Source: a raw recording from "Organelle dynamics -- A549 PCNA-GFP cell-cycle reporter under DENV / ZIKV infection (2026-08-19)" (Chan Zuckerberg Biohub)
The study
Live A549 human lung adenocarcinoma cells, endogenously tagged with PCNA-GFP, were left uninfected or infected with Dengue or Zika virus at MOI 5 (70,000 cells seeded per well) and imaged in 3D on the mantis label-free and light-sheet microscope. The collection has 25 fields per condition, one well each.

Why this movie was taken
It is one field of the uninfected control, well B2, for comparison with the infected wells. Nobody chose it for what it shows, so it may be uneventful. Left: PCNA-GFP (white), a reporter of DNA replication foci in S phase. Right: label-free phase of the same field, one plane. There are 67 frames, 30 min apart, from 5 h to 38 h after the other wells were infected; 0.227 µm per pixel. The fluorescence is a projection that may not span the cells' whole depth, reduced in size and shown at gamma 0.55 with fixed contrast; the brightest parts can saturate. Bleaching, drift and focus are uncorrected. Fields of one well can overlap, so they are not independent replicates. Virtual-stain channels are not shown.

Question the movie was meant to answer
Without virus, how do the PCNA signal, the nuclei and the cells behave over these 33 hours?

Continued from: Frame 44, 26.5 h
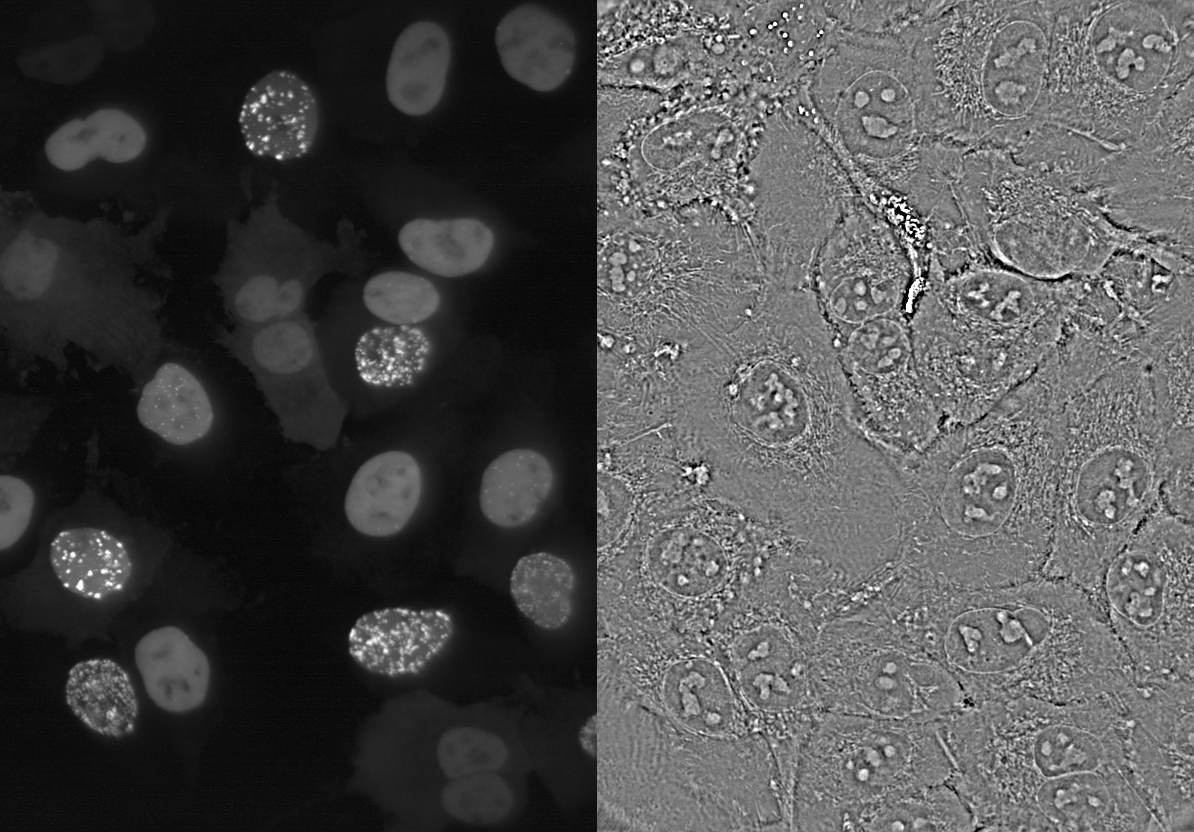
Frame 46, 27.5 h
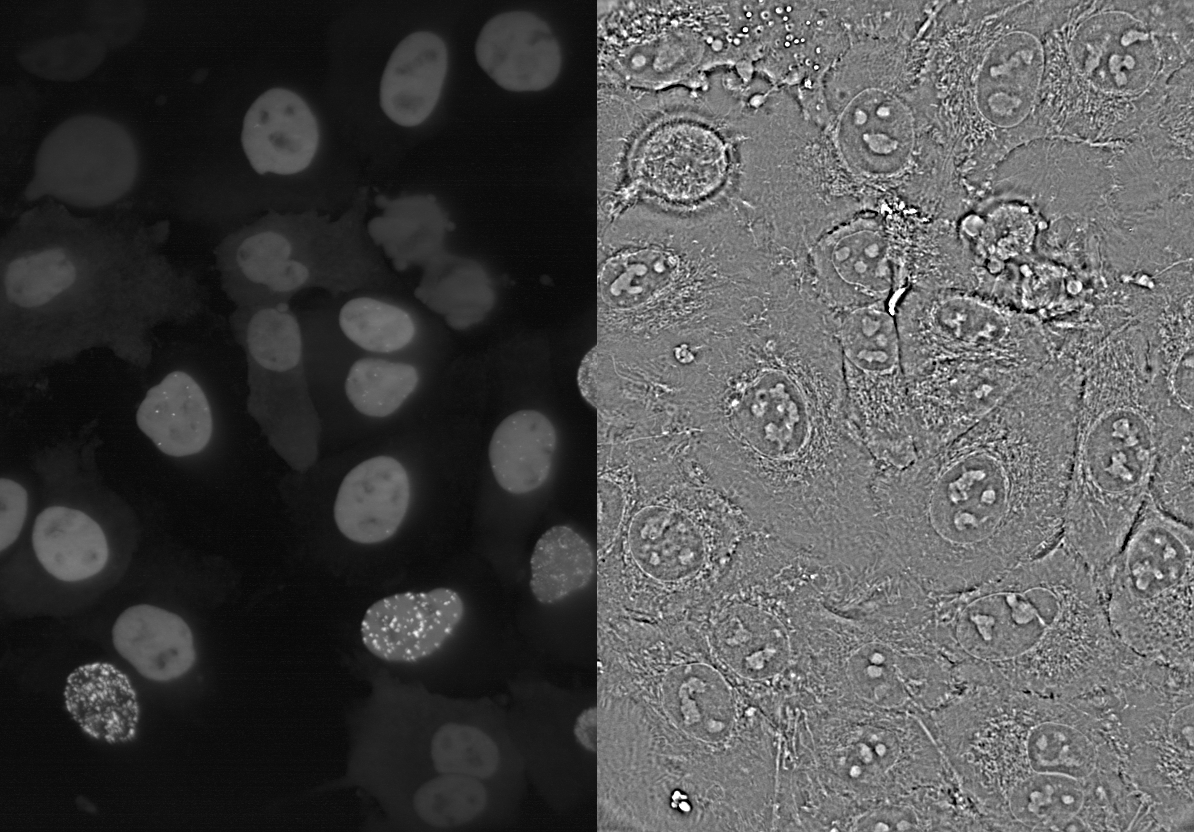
Two cells that had long stayed smooth enter mitosis, ending an extended G2. The right-hand cell still has nuclear PCNA at 26.5 h, but by 27.0 h it is round with PCNA dispersed, consistent with envelope breakdown. By 27.5 h it has split into two blebbing halves, so its faded nucleoli were probably prophase. The upper left cell draws in its margins at 27.0 h and is round with dispersed PCNA at 27.5 h. Both lost bulk foci by 22.5 h, giving G2 of about 4.5 to 5 h, roughly twice that of the earlier dividers.

Replication again ends abruptly: the upper central and left-hand nuclei go from bright late foci to nearly smooth within half an hour, and the right-central nucleus thins to specks by 27.5 h. The lobed lower central nucleus now shows separate foci on rising diffuse PCNA, suggesting that its prolonged S phase is at last ending.

The earlier upper central daughters draw apart, leaving only a narrow junction, which favours separate cells. As they part, a small round body about 2 µm wide and rich in PCNA becomes visible between their nuclei. It is probably a micronucleus around a chromosome left behind at anaphase, which with the upper daughter's lobed nucleus suggests imperfect segregation; no DNA label is present to confirm it.

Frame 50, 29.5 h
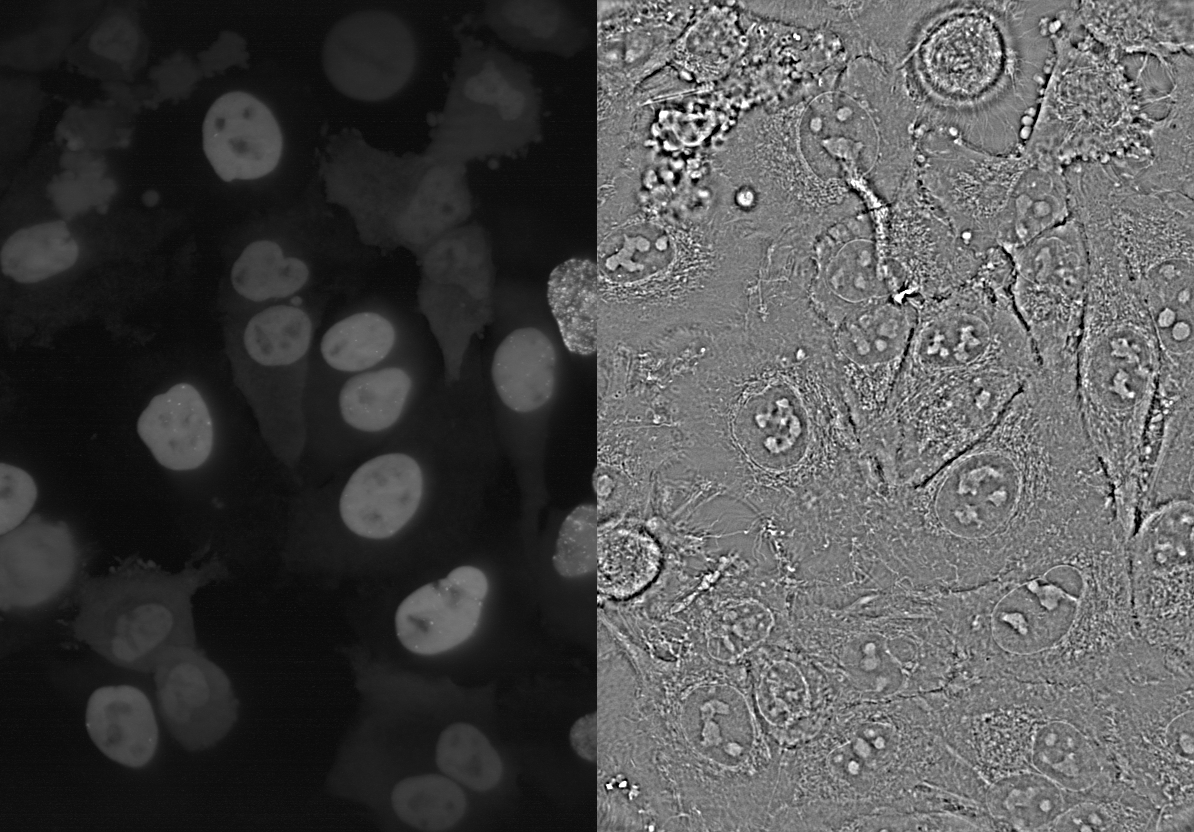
A cluster of mitoses follows the recent wave of S-phase exits, supporting partial synchrony in this field, and one of them goes wrong. The round upper left cell, with a probable metaphase plate at 28.0 h, breaks up by 29.0 h into at least three blebbing bodies rather than two. At 29.5 h only the uppermost holds a clear nucleus, so the cytoplasm was split abnormally, perhaps by a multipolar or disordered cleavage.

A lower left cell divides normally and fast: its PCNA disperses at 28.0 h, it is segregating by 28.5 h, and its daughters have nuclei again by 29.0 h. The upper right corner cell rounds at 29.0 h and appears as two daughters with nuclei at 29.5 h. Its upper right neighbour is round by 29.5 h, and a left-hand cell has been round since 29.0 h, both with dispersed PCNA. G2 lasted about 2 h in the lower left and left-hand cells, 3 h in the corner cell and 5 h in its neighbour, so its length varies widely.

The lobed lower central nucleus finally ends bulk replication, dropping to a few foci at 28.0 h and specks thereafter: an S phase of about 20 h, long even beside the 13.5 to 19 h of its neighbours. Its even, bright PCNA probably reflects released clamps. The lowest left nucleus thins at 28.5 h and is smooth by 29.0 h. Daughters of the earlier right-hand division flatten and rebuild nuclei, but these are irregular and lobed.

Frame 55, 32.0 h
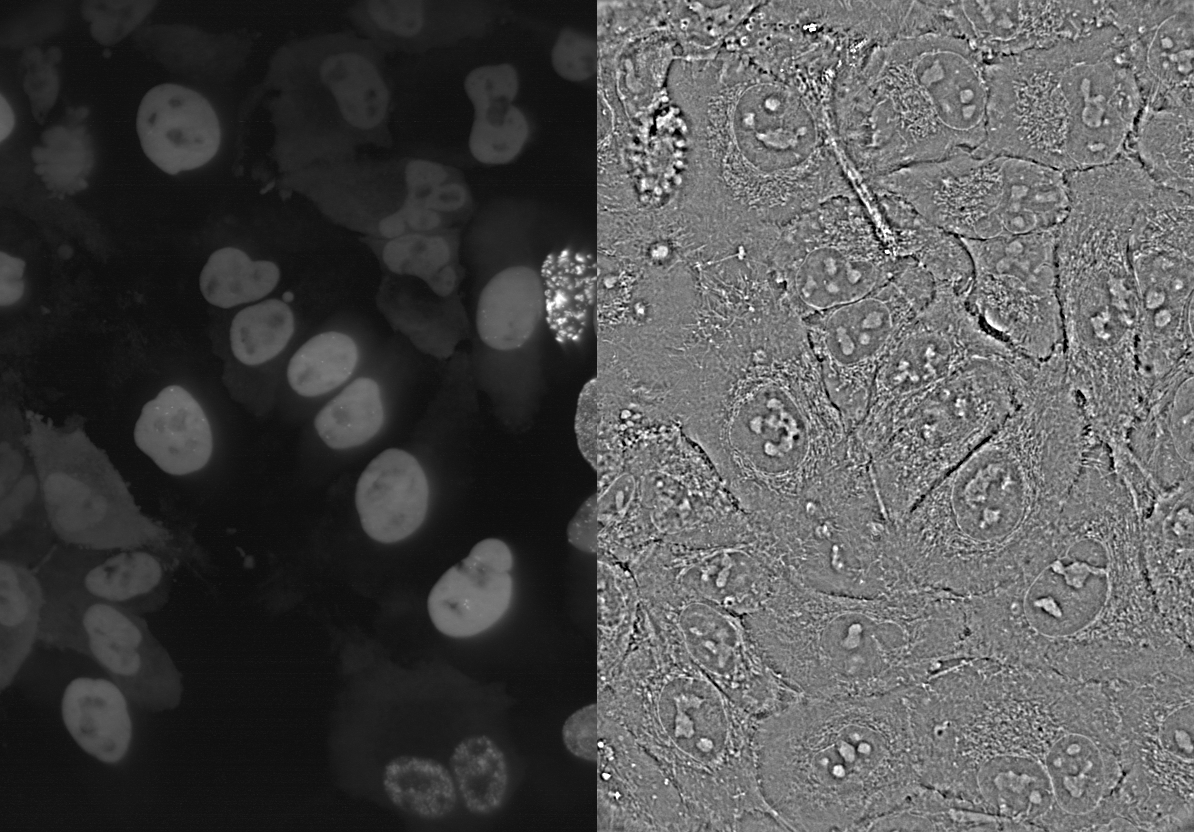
Two nuclei at the bottom enter S together while the mitotic cluster resolves. These touching nuclei are still smooth at 31.0 h, faintly patchy at 31.5 h and filled with coarse PCNA foci at 32.0 h. They are the pair formed by 22.5 h, so G1 lasted about 9 h. One outline has enclosed both since 23.5 h, and phase shows a single granular cluster of organelles beside them, so a binucleate cell whose shared cytoplasm triggers S in both is likely; sister cells that happen to be synchronous are less likely.

The rounded left-hand cell splits into blebbing daughters by 30.0 h, which spread with clear nuclei by 31.0 h, a thin bridge still joining them. Its neighbour cut by the left border loses nuclear PCNA at 30.0 h, about 4.5 h after replication. The upper right cell has divided by 30.0 h, with nuclei in both daughters by 30.5 h. At upper left, the abnormal division leaves a small misshapen nucleus in one body by 31.0 h, while another shows no nucleus and is still blebbing at 32.0 h.

The right-edge nucleus passes from dense foci to intense clusters by 31.5 h, suggesting late S. Five cells remain undivided long after bulk replication: the right-hand oval cell that came from the lower right for about 10 h, the central oval and granule-rich cells for 7 h, and the triangular left and lobed lower central cells for 5.5 and 4 h. The specks lingering in several could be unfinished replicons or repair sites.

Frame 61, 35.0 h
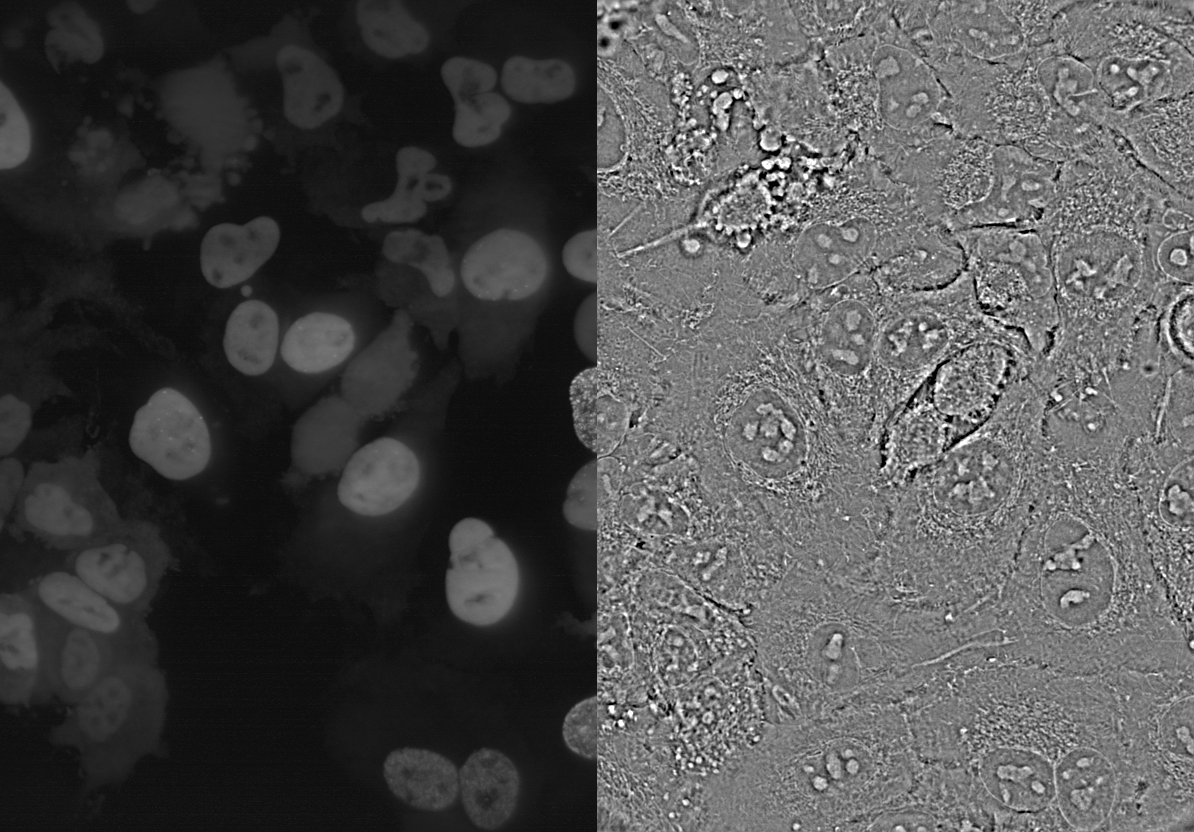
Three more cells go through mitosis, and replication again ends abruptly in another. The lowest left cell goes first: its PCNA disperses by 33.5 h around a probable metaphase plate, two halves appear at 34.0 h, and nuclei are re-forming by 34.5 to 35.0 h. It became smooth at 29.0 h, so its G2 lasted about 4.5 h. The upper left cell, smooth since 27.0 h, loses its nuclear PCNA by 33.5 h and stays round until 34.5 h. At 35.0 h it splits unequally into a large body and a smaller, strongly blebbing one. Beside it, the body left without a nucleus by the earlier abnormal division still blebs.

The lower of two touching central nuclei disperses its PCNA by 34.0 h; paired dark zones at 34.5 h are probably anaphase chromatids, and two halves follow at 35.0 h. This is the upper daughter born at 7.5 h, so one complete cycle is visible: about 3 h of G1, 17 h of S and 6.5 h of G2, some 26.5 h in all. Its touching neighbour, the granule-rich cell, stays in interphase.

The right-edge nucleus drops from intense late-S clusters to smooth between 32.5 and 33.0 h. The bottom pair's coarse foci become finer in step, supporting spread to more forks. Five cells remain undivided about 7 to 13 h after bulk replication, longer than any G2 seen to end in division here, so G2 delay or arrest is increasingly plausible.

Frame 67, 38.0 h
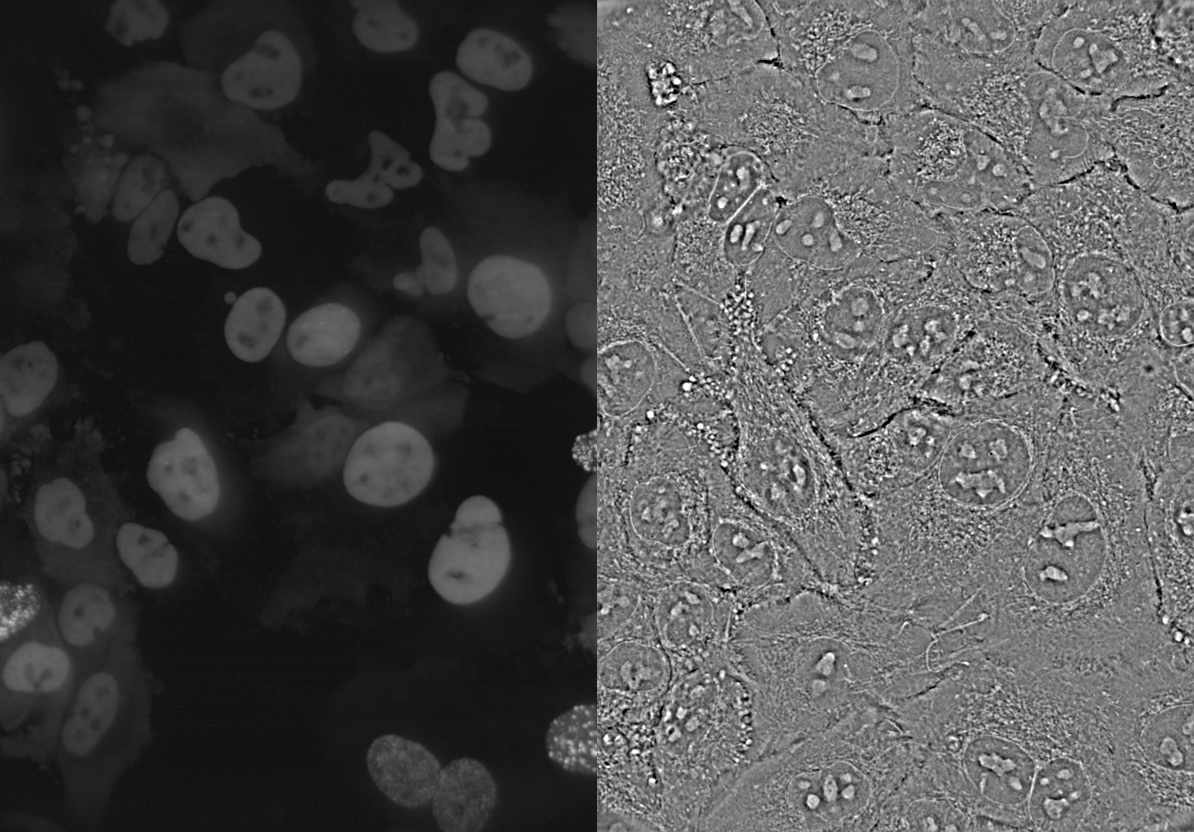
The last dividing cells return to interphase, but one partition fails. At upper left, two small nuclei with PCNA sit side by side in the smaller body from 35.5 h and gain nucleoli by 36.0 h. The larger body spreads with diffuse PCNA, and neither PCNA nor phase shows a nucleus in it up to 38.0 h. Both chromatin sets probably went to one side, leaving a body without a nucleus, so the clamp has nowhere to be imported; a nucleus out of the imaged depth is the alternative. A line between the two small nuclei by 38.0 h may be a later cell boundary.

The central daughters bleb, spread and separate by 36.5 h. A faint nucleus returns in the upper one at 36.0 h but in the lower only by about 37.0 h, so import recovers 1 to 2 h after they split; cytoplasmic signal persists at 38.0 h. Earlier daughters usually needed 0.5 to 1 h.

The lower right edge nucleus goes from fine foci to bright, separate ones, suggesting late S, while the bottom pair keeps replicating in step, about 6 h in. Five cells end undivided: the right-hand oval cell 16 h, the central oval and granule-rich cells 13 h, the triangular left cell 11.5 h and the lobed cell 10 h after bulk replication. This strengthens the case for G2 delay or arrest. The triangular cell elongates and crawls, so it is alive. Uninfected cells thus cycle and divide to the end, but with long S phases, widely varying G2 and several faulty divisions.

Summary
PCNA clamps load onto DNA at replication forks and are released when copying ends, so each nucleus reports its own progress through S phase. At 5.0 h most labelled nuclei held smooth PCNA. Between 5.5 and 12 h many filled with foci, and at 13 to 14 h nearly all visible labelled nuclei were replicating. Fine, crowded foci gave way to fewer, brighter ones, many at the nuclear rim, consistent with a shift to late-replicating heterochromatin. Bulk foci then often vanished within 0.5 to 1 h, leaving even PCNA, as expected in G2. Most such exits came between 20.5 and 29 h. Divisions followed, clustering at 27 to 31 h: cells rounded, PCNA dispersed as the envelope probably broke down, and daughters usually regained nuclear PCNA within about an hour. Several divisions were faulty. Cells crawled, contracted and respread throughout. By 38.0 h most labelled nuclei were smooth again, a probable mix of new G1 cells and delayed G2 cells.

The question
The movie answers partly. Without virus, nuclei pass through the full sequence of smooth PCNA, foci, smooth PCNA and division, and the cells remain adherent and motile. The frames at 5.0, 13.0, 20.5, 26.5 and 38.0 h show this as a partly synchronous wave. Two other control fields keep a mixture of stages throughout, so the wave is local. In 13 nuclei seen to enter and leave it, S phase took about 13.5 to 20 h, typically 16 to 17 h, against about 7 h in HeLa cells followed with a PCNA probe (PMC3447815). G2 before division lasted about 1.5 to 6.5 h, and one full cycle took about 26.5 h. Five cells stayed undivided for 10 to 16 h after bulk replication. G1 and G2 cannot be told apart in single frames, some cells lack visible PCNA, others leave the field, and focus and bleaching are uncorrected. One field cannot give population rates or show what infection changes.

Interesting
Slow S phase and long G2 are common here, not confined to one cell. The lobed lower central cell is the clearest case: its foci faded and returned twice over about 20 h, and it then stayed undivided with a large, smooth nucleus. Replication stress followed by G2 arrest is plausible; light damage or the tag could contribute. Staining for γH2AX, phospho-CHK1 and cyclin B1, plus a lower light dose, would test it.

Faulty divisions recur. The bottom pair of nuclei, formed by 22.5 h, shares one outline from 23.5 h and entered S together near 31.5 to 32 h, so cytokinesis probably failed. At upper left, one cell broke into at least three bodies at 29 h, one without a visible nucleus, and another at 35 h left two small nuclei on one side and none on the other. A probable micronucleus and lobed daughter nuclei also appear. Lobed and multiple nuclei occur in other control fields, so infected wells must be judged against this background. DNA and membrane markers would confirm the partitions.

Two neighbouring cells without visible PCNA-GFP divided at 15 to 17 h. An untagged or low-expressing clone is likely, and would bias fluorescence-only counts. PCNA immunostaining and single-cell genotyping would test this.

